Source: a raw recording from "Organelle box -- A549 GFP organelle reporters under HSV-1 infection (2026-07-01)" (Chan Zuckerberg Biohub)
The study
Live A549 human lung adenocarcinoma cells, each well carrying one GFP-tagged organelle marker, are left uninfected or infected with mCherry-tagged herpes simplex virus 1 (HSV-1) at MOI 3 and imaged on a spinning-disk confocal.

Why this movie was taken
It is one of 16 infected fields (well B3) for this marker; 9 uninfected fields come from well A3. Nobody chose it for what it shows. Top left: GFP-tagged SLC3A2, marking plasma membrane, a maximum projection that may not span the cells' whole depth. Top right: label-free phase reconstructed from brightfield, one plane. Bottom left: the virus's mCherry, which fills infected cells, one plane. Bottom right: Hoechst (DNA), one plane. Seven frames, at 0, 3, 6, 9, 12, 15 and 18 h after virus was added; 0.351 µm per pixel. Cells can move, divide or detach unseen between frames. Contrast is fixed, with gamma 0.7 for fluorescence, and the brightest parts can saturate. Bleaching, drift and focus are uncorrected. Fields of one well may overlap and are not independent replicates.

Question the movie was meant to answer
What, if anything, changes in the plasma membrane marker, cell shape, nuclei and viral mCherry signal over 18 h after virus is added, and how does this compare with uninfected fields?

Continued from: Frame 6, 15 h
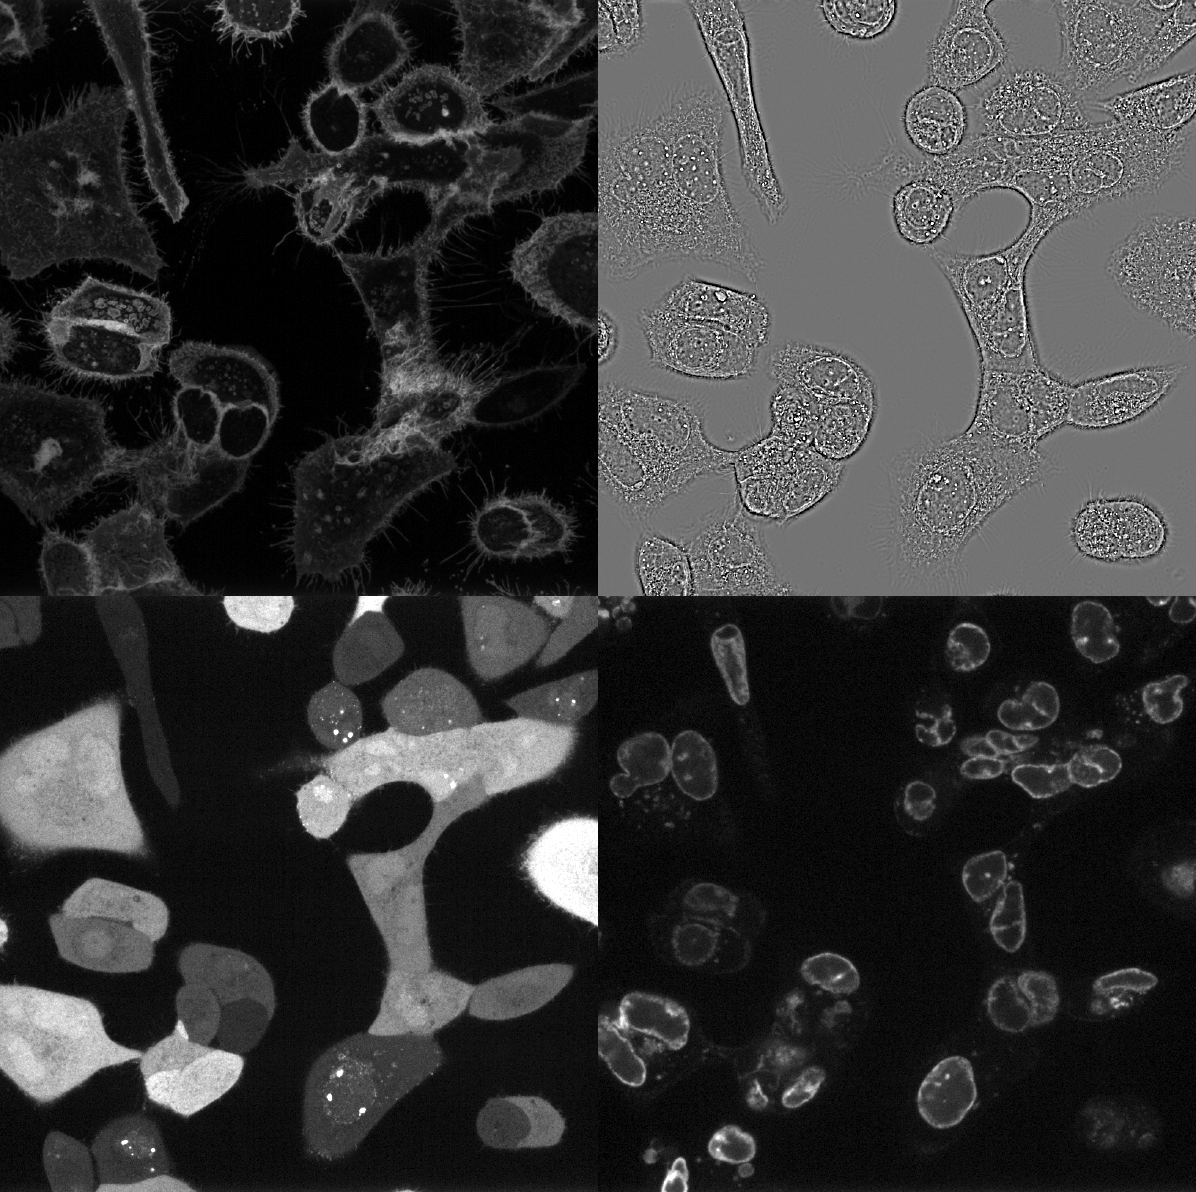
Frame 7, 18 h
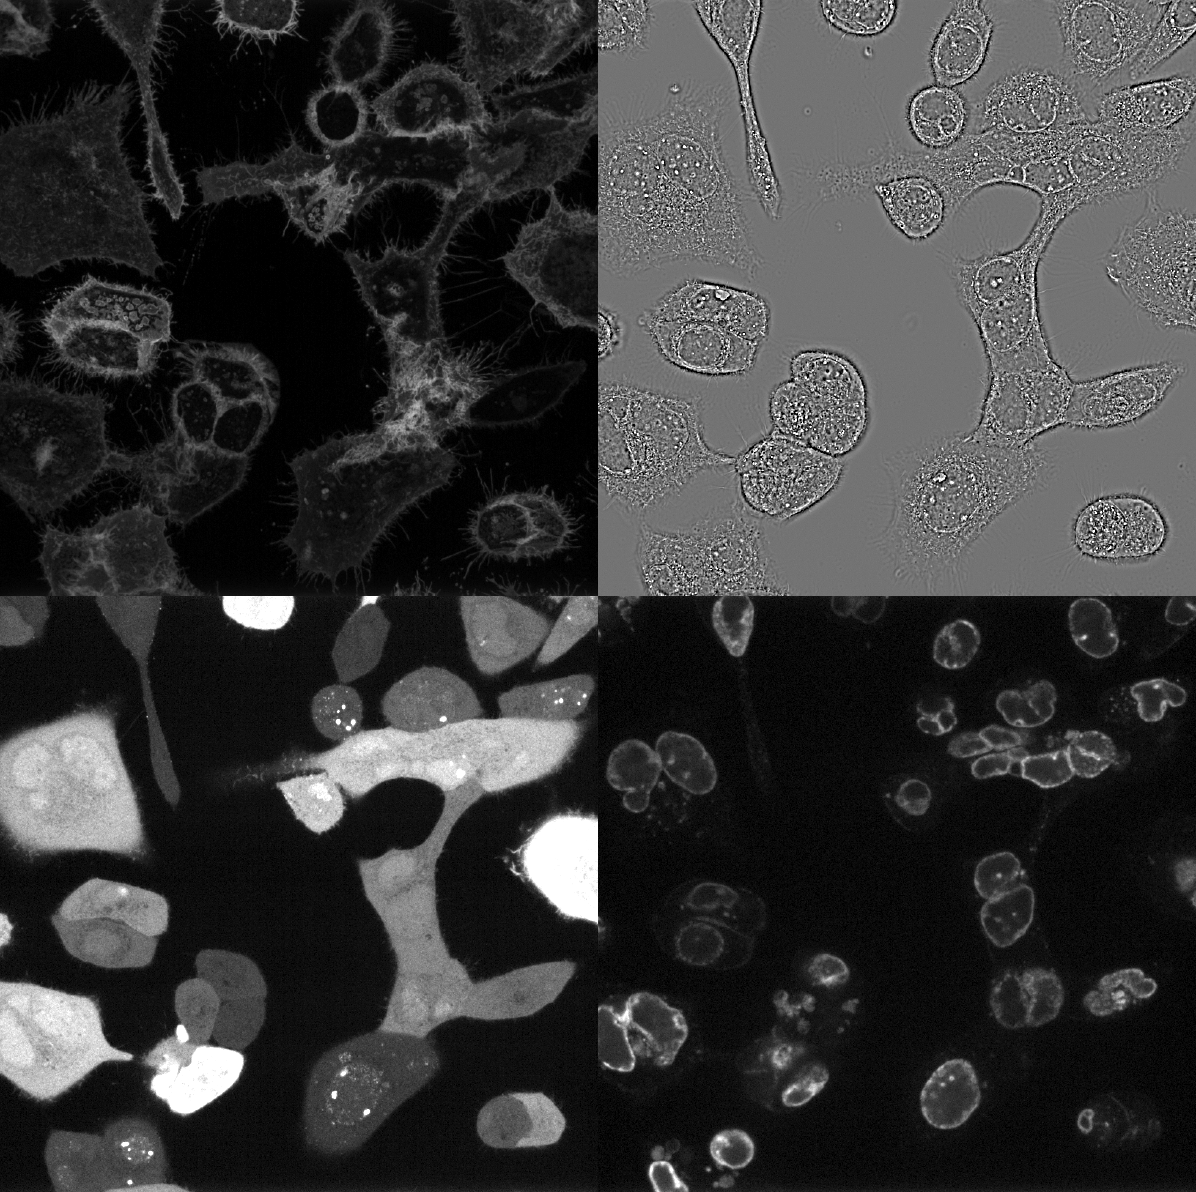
Every cell that can be measured now clearly expresses mCherry, yet most remain attached, so 18 h has not brought wholesale lysis or detachment. In the large left cell, the nuclei have kept enlarging, to about 1.7 times their summed 0 h section, with sparse Hoechst inside a DNA rim. That supports replication compartments. mCherry there is brighter, but it has stayed about 1.2-fold stronger in nuclei than in cytoplasm since 9 h, so the nuclear lobes may only show how the protein partitions.

Fusion may be extending. The oval cell beside the central column has reached roughly four-fifths of the column's mCherry, and the sharp step of 15 h has become a gradual slope. The crescent cell and its neighbour in the lower-left cluster have also equalised. However, SLC3A2 still outlines a boundary in that cluster, so parallel expression remains possible. Sharp mCherry steps persist in the left-hand and lower-right pairs, so fusion is not general.

The SLC3A2 patch beside the large left cell's nuclei, already in clumps at 15 h, has dispersed, perhaps through Golgi or recycling-compartment breakdown, but the one in the lower-left cell persists. The column's tangle has grown. Uninfected fields also develop branching, fibrous contacts by 18 h, so the tangle is not by itself a viral sign. The very bright right-hand cell has become more angular, probably spreading.

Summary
HSV-1 delivers its DNA to the nucleus, then uses the cell to express viral genes and copy the genome. Here mCherry was absent at 0 and 3 h, detectable in a few A549 cells at 6 h, in most by 9 h, and in every measurable nucleus by 12 h, though barely in some, with large differences between neighbours throughout.

Contraction came before most reporter expression. By 3–6 h many spread cells had withdrawn or rounded, leaving SLC3A2-positive retraction fibres. Several had re-spread by 9 h, while others stayed round. Nuclear DNA retreated to rims and septa in a few nuclei at 6 h and in about half by 9 h, and nuclei of the large left cell swelled, consistent with replication compartments.

Some neighbours probably fused, the first pair by 6 h. SLC3A2 still outlined cells at the end, but round or ring-edged patches formed in several cells from 6 h onward. Most cells remained attached, so death was not widespread by 18 h.

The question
Three uninfected fields kept mCherry at background, kept dividing and spread to cover 98–100% of the field. Cell cover here fell from 79% to 66%, and two other infected fields fell similarly, so contraction belongs to the infected well (0, 6 and 18 h). Rim-bright nuclei rose from 4% to 60% here (0 and 15 h) but showed no sustained rise in uninfected fields. The upper spindle links margination to infection in one cell: its nucleus was textured while mCherry was barely detectable at 12 h and hollowed as mCherry rose at 15 h.

SLC3A2 signal per covered area halved in all three infected fields and held or rose in the uninfected ones, so bleaching alone cannot explain it. Much of the fall came with contraction at 3–6 h; rounding, projection depth or real loss could contribute. Hoechst dimmed in both wells, though earlier in the infected one. Fibrous contacts also formed without virus, so the column's tangle is not specific. One well per condition means well effects are not excluded.

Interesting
1. Contraction was reversible in some cells, largely preceded detectable mCherry and did not occur in the uninfected fields. Viral entry, early gene products or inoculum handling could cause it. I am confident of the shape change, not its cause. Compare mock, UV-inactivated and replication-blocked virus at 5-minute intervals.

2. Fusion probably came in steps: the polygonal cell's two nuclei by 6 h, the long central cell by 9 h and the column by 12 h, each with even mCherry where separate cells had lain. The 6 h event is early enough to ask whether incoming virions contributed; virions of a syncytial strain can fuse cells without viral protein synthesis (PMC1779275). Confidence is moderate. Mix differently labelled cells and use gB-deficient virus made on complementing cells.

3. Several cells with dim diffuse mCherry carry the brightest puncta (15 and 18 h), some over the nucleus. These could be viral assemblies, aggregates or lysosomal mCherry. I am fairly sure of the pattern here, unsure of its identity. Stain for ICP8, capsid protein and LAMP1 in z-stacks.

